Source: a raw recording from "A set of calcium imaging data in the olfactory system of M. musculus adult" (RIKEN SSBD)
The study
In vivo two-photon GCaMP imaging of sensory neurons, their axon terminals in olfactory bulb glomeruli, and mitral/tufted (M/T) cells, comparing activity during nasal airflow and during odors at several dilutions.

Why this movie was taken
It is one of many odor trials, not chosen for what it shows. A living, tracheotomized mouse expresses GCaMP3 (brighter when calcium rises) in M/T cells; that these are dendrites in glomeruli is inferred. Odor 'Hex' (hexanoic acid or hexanal), 1:100, read from the file label, is given for 12 s. Onset near 55 s is inferred from signal timing in sampled trials, so the end would be near 67 s. Artificial sniffing, one cycle per 0.6 s, is also inferred. Both panels show the same 342 x 24 µm strip, 0.66 µm per pixel. Top: gray fluorescence. Bottom: dF/F against the 48-53 s mean, blurred 4 µm: black no change, red +30%, yellow +80%, white +150% or more, blue -25%, cyan -50%. 281 frames, 0.100 s apart, each averaging 3 scans, cover 48.0-75.9 s of 81 s. Detector offset is not subtracted, and motion and bleaching are uncorrected.

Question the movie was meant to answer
Does fluorescence along the strip change around the odor period, and if so where, when and in which direction?

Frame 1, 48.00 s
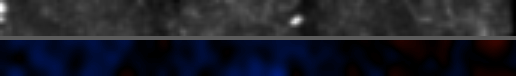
Mitral and tufted (M/T) cells are the olfactory bulb's output neurons. Each typically sends one primary dendrite into a glomerulus, where axons of sensory neurons sharing one odorant receptor release glutamate onto it. Periglomerular and short-axon cells there shape this drive, and much of their action is inhibitory, so an odor can raise M/T calcium in one glomerulus and lower it in its neighbor. Airflow alone can also drive sensory neurons, some of which are mechanosensitive, so the artificial sniffing probably gives these cells rhythmic input even without odor. The trial asks how Hex changes that ongoing activity.

About seven seconds before the inferred onset, the M/T neuropil is near its pre-odor level. Dim, finely textured patches roughly 80-130 µm wide, separated by darker gaps, fit dendritic tufts in neighboring glomeruli, though this strip cannot prove their borders. A compact bright body, several micrometers across, beside one gap may be a cell body or a strongly labeled process; its brightness alone does not mean it is active. Calcium signal sits slightly below the baseline mean across much of two patches and slightly above it near the far end of the third. Such weak differences could reflect sniff phase, noise or brain movement, and no odor response is expected yet.

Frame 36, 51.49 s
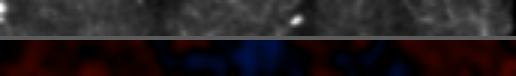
The M/T tufts are already rocking to the sniff rhythm before any odor, around an unchanged resting level. Calcium signal in the middle patch crests near 48.3, 48.9, 49.6 and 50.2 s and sinks between, swinging from about +11% to -10%, with a weaker crest at 50.7 s and another at 51.4 s. The first patch swings about half as much and tends to peak slightly later. Because these frames belong to the baseline window, departures on both sides of zero are built in.

The 0.6 s spacing matches the inferred artificial sniff, so airflow probably drives these tufts through mechanosensitive or spontaneously active sensory axons; sensory input locks to sniffing without added odor in other mice too [PMC7378796]. Some crests are weak, so the drive varies from cycle to cycle. The third patch follows the rhythm only faintly. Its two halves sometimes take opposite signs, as at 48.6 and 50.9 s, but by only about 5%, so calling them two units is still premature. The compact body stays within a fraction of a micrometer, arguing against movement as the source.

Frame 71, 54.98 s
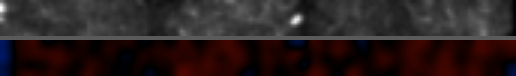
The M/T tufts are still in airflow-paced resting activity right up to the inferred odor onset, with no odor response yet. The middle patch rises and falls once every 0.6 s, cresting at about +6-8% near 52.0, 52.5, 53.2, 53.7 and 54.4 s and sinking to about -5 to -9% between, so its cycle average stays at rest. The first patch shares most of these crests but skips the one near 52.5 s, when it is about 5% low, so the two do not receive identical drive.

Crests that return on schedule fit sensory input carried by each airflow pulse, and unequal swings in neighboring patches fit glomeruli whose receptors differ in sensitivity to airflow. A shared brain movement would be expected to affect all patches alike, yet the third patch barely follows. Its far half rises apart from its near half at 52.68 s, by about 7%, which hints at two units. A drop at the strip's very edge, beside a bright structure, probably reflects small movement. GCaMP3 blurs single sniffs but plainly does not erase them, so a convincing odor effect must exceed this swing or shift the cycle average.

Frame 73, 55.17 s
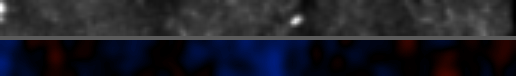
The M/T tufts in the middle patch pass into the falling phase of their sniff cycle at the inferred odor onset, with no clear odor effect yet. Their calcium signal drops from about +4% to -5% on average, and to -10% or more in places, within 0.2 s. The loss shows first at 55.07 s beside the compact body, then covers most of the patch by 55.17 s. The first patch also dips slightly, apart from a small raised spot, while the third stays near rest, with raised spots toward its far end.

The middle patch's last trough came near 54.7 s, so another is due about 0.6 s later, and the present fall is no larger than earlier ones. Waning of one airflow-driven volley, with calcium clearing before the next, explains it best. Inhibition by periglomerular or short-axon cells driven from other glomeruli could also lower ongoing firing, but it is not needed here. Only a trough that deepens or outlasts the cycle would show suppression.

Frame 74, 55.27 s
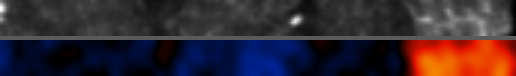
M/T dendrites in the far half of the third patch are now strongly excited, the first clear candidate odor response. Their calcium signal jumps from near baseline to very roughly +45% within one 0.1 s frame, across about 70 µm, and fine branching processes brighten in place while the compact body stays still, so movement is an unlikely cause. Hex probably activated sensory axons feeding this glomerulus, whose glutamate depolarized many tufts together; back-propagating spikes and dendritic calcium channels could then load them with calcium this quickly. The raised spots at 55.17 s may have been its beginning, but were no larger than noise.

The response stops sharply at the near half, which stays at or slightly below its mean. This strongly supports two functional units, probably separate glomeruli. The middle patch is about 10% low and the first patch weakly low, but both sit where their sniff-cycle trough is due, and the middle patch has been this low before odor. The far unit's excitation therefore has no demonstrable inhibitory effect on its neighbors at this moment.

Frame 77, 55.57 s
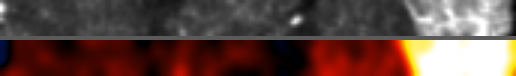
The M/T tufts in the far unit are still loading with calcium, from very roughly +45% to well over +100% at 55.37 s and beyond the +150% display ceiling across most of the unit by 55.47 s. The tuft branches change little in brightness from then to 55.57 s, so the rise may be slowing, though clipping hides the peak. This steep climb takes about half an inferred sniff cycle, which fits one strong volley of Hex-driven sensory input, probably amplified by external tufted cells and dendrite-to-dendrite glutamate spillover within the glomerulus.

The middle patch climbs out of its trough to about +8%, no more than its ordinary sniff crest before odor. The first patch reaches about +8% as well. The near half rises most, by about 15%, already more than any of its pre-odor crests. Weak odor drive to the near half is therefore likely; scattered light from the bright unit fits poorly, because the rise is not concentrated at their shared border.

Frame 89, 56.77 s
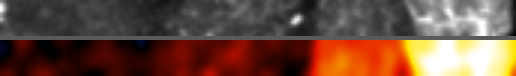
M/T tufts in the near half of the third patch now join the odor response, more slowly and weakly than the far unit. Their calcium signal climbs in steps, one per sniff: about +23% at 55.67 s, +33% near 56.3 s and +44% by 56.77 s, falling back between. Calcium that has not cleared between sniffs could sum this way; sensory glutamate release that itself grows over successive sniffs is another possibility, and such facilitating input, including to hexanoic acid, has been imaged in other mice [PMC8059884]. The sharp outer border and persistence favor real excitation.

The far unit beats with the same period. It dips slightly near 55.87 s, then to about +93% at 56.47 s, and reloads each time, so each airflow pulse delivers a fresh Hex volley and GCaMP3 follows it.

The middle patch still swings with the sniff, from about -3% to +14%, and the first between +4% and +14%; both averages edge above rest. A slanting process in the middle patch stands out at 55.97 and 56.57 s because the surrounding neuropil is in its trough. The compact body shows no matching change, so the dips look like sniff cycles rather than focus shifts.

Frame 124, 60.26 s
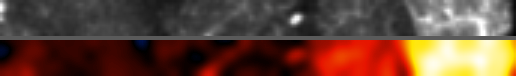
The M/T tufts in both responding units are being re-excited by every sniff while the odor is presumably on. In the far unit, calcium signal swings from about +80% to +140% once per 0.6 s. After its first two, largely clipped volleys the cycle average settles near +114% and hardly changes through 60.26 s. The crests ease only slightly, with the clipped area shrinking from about a third of the unit to a tenth, so adaptation after the initial peak is fast and then nearly stalls. Odor-bearing airflow evidently reloads these dendrites as quickly as calcium clears.

The near unit swings more weakly, roughly +20% to +45%. Its cycle average sags from about +36% to +30% and then recovers, too little to call adaptation.

The middle and first patches keep their sniff rhythm on a slightly raised average, about +9% and +7%, with one larger joint crest near 58.0 s; weak Hex drive or a small airflow change could lift them. The slanting process slowly gains on its flanks and still rises and falls with the sniff, which favors an active dendrite. A slow shift of about 1 µm in the compact body contributes to the paired gain and loss beside it.

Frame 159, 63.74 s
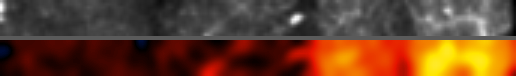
The two responding units now diverge while the odor is presumably still on: the far unit's M/T tufts respond less to each sniff as the near unit's respond more. The far unit's crests fall gradually from about +135% to +112% and its troughs from +78% to +60%, a loss of about a fifth in cycle average; the large drops between neighboring moments are sniff swings on top of this. The near unit's average climbs from about +32-38% to +55%, its troughs rising with its crests.

Opposite trends argue against bleaching or one uniform focus shift. The far unit's sensory neurons are probably desensitizing; in other mice, habituation to a long odor reflected reduced peripheral input, with axon terminals still able to release [PMC4585128]. Local GABA curbing release or tuft firing remains possible. The near unit may be receiving sensory input that facilitates over sniffs; release from inhibition by the far unit is a guess.

The middle and first patches remain modestly raised, averaging roughly +7-16% and +6-12%, with sniff crests reaching about +23% in the middle patch after 62.7 s.

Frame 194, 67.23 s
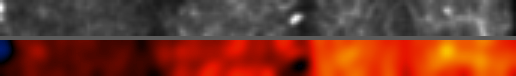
The M/T tufts of the far unit keep losing strength while still answering every sniff. Their crests fall from about +112% to +94% and their troughs from +60% to +50%. The low value at 67.23 s is an on-schedule trough, so the unit has not truly converged with its neighbor and no odor offset is visible yet. This slow decline began well before the inferred odor end, which fits sensory adaptation or growing inhibition better than odor removal. The near unit also eases, its cycle average slipping from about +56% to +42-49%.

The middle patch changes most: its cycle average rises from about +13% to +25% near 64.5-65 s and stays there, with crests to about +36%, while the first patch rises only to about +16% and then falls back to +10%. This lasts several sniffs and moves the troughs as well as the crests. Weak late sensory drive that facilitates over sniffs, or less inhibition as the far unit adapts, could explain it. The slow shift of the compact body accounts for the loss beside it but is too gradual, and too small, to explain a patch-wide rise that coincides with a decline next door.

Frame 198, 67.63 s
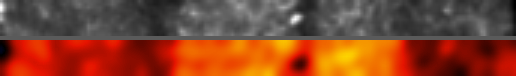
The M/T tufts have reached apparent odor offset, with neighboring glomerular units moving in opposite directions. The far unit, due to reload from its 67.23 s trough, instead keeps falling, from about +50% to +15% in 0.4 s, its branches dimming in place. The missing volley marks withdrawn sensory drive, and the fall, with a time constant near 0.3 s, shows how fast this GCaMP3 signal can clear. The near unit climbs to about +63% by 67.43 s, then levels off. The middle patch rises on its usual sniff phase, but further than any earlier crest, to about +47% by 67.53 s; the first patch reaches about +25% slightly later, as it often does within the cycle.

These sharply bordered changes, with the compact body still, argue against drift, and three other trials of this odor show a similar reversal. The middle patch's extra rise is therefore probably a real off-response. Release from lateral inhibition could unmask or rebound-excite these tufts; residual odor reaching another receptor, or an airflow change at valve switching, are alternatives. Less than one sniff has passed, so persistence must decide.

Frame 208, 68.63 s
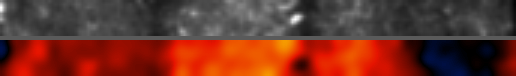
The M/T tufts of the middle patch sustain their off-response, with the familiar sniff rhythm now riding on a higher level. Their calcium signal falls from very roughly +47% to +30% by 67.83 s, recovers to about +46% at 68.13 s, sags by 68.53 s and rises again by 68.63 s. The swing is about the size seen during odor and somewhat larger than before it, while the cycle average has risen from about +25% to almost +40%, so offset mainly adds a steady component to airflow-paced drive. Release from inhibition, lingering odor or stronger airflow input could each supply it. The first patch stays raised too, averaging about +22%, its clearest elevation so far.

The near unit peaks at about +66% at 67.83 s, just as the middle patch dips, which argues against one shared focus shift. It then declines to about +35%, probably as sensory drive fades and calcium clears.

The far unit reaches baseline by about 68.0 s and sits at -1 to -2% on average by 68.63 s, with only patches lower. Its sniff beat has also disappeared, unlike its neighbors', so Hex-driven volleys have stopped; a true undershoot is not yet established.

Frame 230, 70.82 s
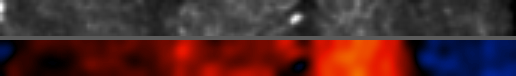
The M/T tufts are separating after the inferred odor end: the middle patch's off-response wanes while the near unit remains excited. The middle patch keeps beating at the sniff rate, but its crests fall from about +47% to +29% and its average from about +36% to +25%, so its release or rebound outlasted several sniffs and is fading. The first patch sinks from about +22% to +8%.

The near unit dips to about +28% at 69.32 s, then regains +45-47% by 70.1-70.2 s and averages near +39%. Holding this level more than three seconds after offset is too long for GCaMP3 decay alone, given the far unit's clearance within a second; lingering odor, continued airflow drive or reduced inhibition could sustain it. Some crests, at 69.62 and 70.22 s, fall in the middle patch's troughs, compatible with a later sniff phase or mutual inhibition and hard to explain by one shared focus shift.

The far unit slides slowly to about 8-9% below baseline and shows no sniff beat while its neighbors do. Lost sensory tone, lingering inhibition or depressed sensory release is plausible; gradual drift or bleaching could contribute to the level.

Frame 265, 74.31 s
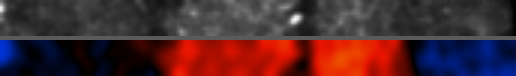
The M/T tufts have not returned to a uniform resting state about seven seconds after the inferred odor end: two units remain raised, while their neighbors sit at or below baseline. The near unit holds about +38-43% until 72 s, then loses roughly a third of its cycle average, reaching about +28% by 73.5-74.3 s, so its after-response is now clearly waning. The middle patch has stopped waning. It beats with each sniff between about +10% and +25-28%, around a steady average near +19%, well above its pre-odor level.

GCaMP3 decay cannot hold such a level for seconds. Airflow probably keeps driving these tufts while their gain stays raised or inhibition reduced; residual odor bound in the nasal mucus is an alternative for both units.

The far unit settles about 9-12% below baseline without a detectable sniff beat. Since its neighbors still beat, the airflow has not stopped. Lasting inhibition or depressed sensory release could cause the deficit. The first patch hovers between about +3% and -5%, so slow drift or bleaching common to the strip can account for at most a small part of it.

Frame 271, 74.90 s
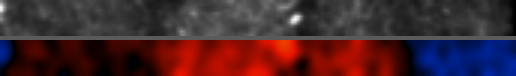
The M/T tufts of neighboring units are now moving in opposite directions within about one inferred sniff. The near unit loses calcium signal, from very roughly +35-45% to +25% by 74.50 s and +15-20% by 74.70 s, then levels off. This pace fits one missed or weakened volley of input followed by GCaMP3 decay, so its long after-response may be ending, or this may be only a deeper trough.

The middle patch dips to about +15-20% at 74.41-74.50 s, then reloads to +25-30% by 74.80 s. The first patch follows, crossing from slightly below baseline to about +5-10%. This order resembles the offset response and fits an airflow-driven volley reaching the two at different latencies; inhibition of the near unit by the middle patch is a guess.

The compact body stays put, and these opposite changes argue against uniform drift. The first patch's recovery weakens bleaching as the cause of its earlier dip. The far unit stays steadily 10-15% low, without joining the volley, as expected if its input or tufts remain suppressed.

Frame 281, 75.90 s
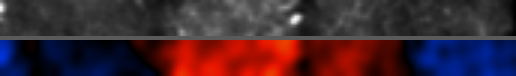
The M/T tufts of the middle patch keep a rhythmic after-response at the end of the movie, almost nine seconds after the inferred odor end. Their calcium signal falls from very roughly +22% to +9% by 75.10 s, reloads to about +25% at 75.40 s, sags at 75.60-75.70 s and recovers by 75.90 s. Crests about 0.6 s apart match the inferred sniff cycle and the pre-odor rhythm, so airflow-driven volleys probably pace these tufts. Falls over 0.2-0.3 s are within what this GCaMP3 signal can follow, since the far unit cleared about as quickly at offset.

The first patch still swings around baseline: it stays raised at 75.60 s as the middle patch falls and is low at 75.90 s as that patch rises, compatible with a later latency. The near unit briefly holds about +20% at 75.10-75.20 s, then settles near +14%, continuing its wane rather than recovering from a single missed volley. The far unit remains about 12% low without a sniff beat, as if its airflow-driven input or its tufts remain suppressed; slow drift or bleaching could still add to the deficit.

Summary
M/T cells extend dendritic tufts into glomeruli, where sensory axons excite them and local interneurons shape or suppress their activity. Before 55 s, tufts in the middle patch, and more weakly the first, already beat once per 0.6 s, by about ±6% and ±4%, probably driven by airflow. At 55.27 s the far unit's tufts loaded abruptly with calcium, passing the +150% display ceiling by 55.47 s. They were then reloaded by every sniff, swinging between about +80% and +140% on a plateau until about 60 s and declining gradually to about +50-95% by 67 s, probably through sensory adaptation, inhibition or both. The near unit joined more slowly, reaching sniff crests near +50% by 56.9 s and a cycle average near +55% by 63-64 s. The middle and first patches rose weakly during the odor.

Around the inferred odor end, the far unit missed its next volley, fell to baseline by 68 s with a time constant near 0.3 s, then drifted to about 12% below it and lost its sniff beat. The middle patch rose to about +47% at 67.53 s, waned, and kept beating around +19% until 75.9 s. The near unit stayed near +40% until 72 s, then waned to about +15%. The first patch averaged about +22% just after offset, then returned to baseline.

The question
Yes: fluorescence changes around the inferred odor period, differently in each unit. The far unit increases from 55.27 s, beats with the sniff, declines after about 60 s, collapses at 67.3-68 s and then lies below baseline. The near unit increases within about a second and outlasts the odor. The middle patch averages about +10% early in the odor, about +25% from 65 s and almost +40% after offset. The first patch averages about +5-15% during odor, with its clearest rise just after offset.

The movie answers where, when and direction clearly for the increases (55.27, 63.74 and 68.63 s). Sniff-rate movement is unlikely: the compact body does not move with the sniff during or after odor, and the far unit loses its beat after offset while its neighbors keep theirs. Three other trials of the same odor repeat the far response, its offset and undershoot, the slower near response and the middle patch's rise at offset, though sizes vary. Those repeats make chance drift unlikely. Without a blank-valve trial or recorded valve times, they cannot separate odor from valve-related airflow.

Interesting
1. The middle patch responds most strongly after offset (67.43-68.63 s). Release from lateral inhibition could unmask or rebound-excite its tufts, but its average was above rest, not below, during odor, and strong lateral inhibition between glomeruli is reported to be scarce [PMC6367436]. Residual odor or a valve-related airflow change could also do it. I am confident of the rise, unsure of its cause. Varying odor duration, blank-valve trials and local GABA receptor block would test this.

2. The adjoining far and near units diverge during odor (60-64 s) and after it. Their sensory input may adapt in one glomerulus and facilitate in the other; both patterns occur in glutamate release onto M/T tufts [PMC8059884]. Local inhibition may also differ. I am confident they diverge, but not about the mechanism. Imaging sensory terminals and M/T tufts together in two colors, across odor dilutions, could separate input from circuit effects.

3. The far unit's undershoot deepens over about eight seconds without a sniff beat, while the middle patch keeps beating. It recurs at about 9-12% in the other trials. In the two trials framed on almost the same tissue, the far unit starts at a similar brightness relative to the first patch as here, which argues against permanent bleaching. Hex may suppress tonic sensory release or the tufts themselves, shifting the balance of airflow-driven activity between glomeruli. Confidence is moderate in the drop and low in its cause. Recorded sniff phase, motion correction, longer recovery and periods without airflow would test it.

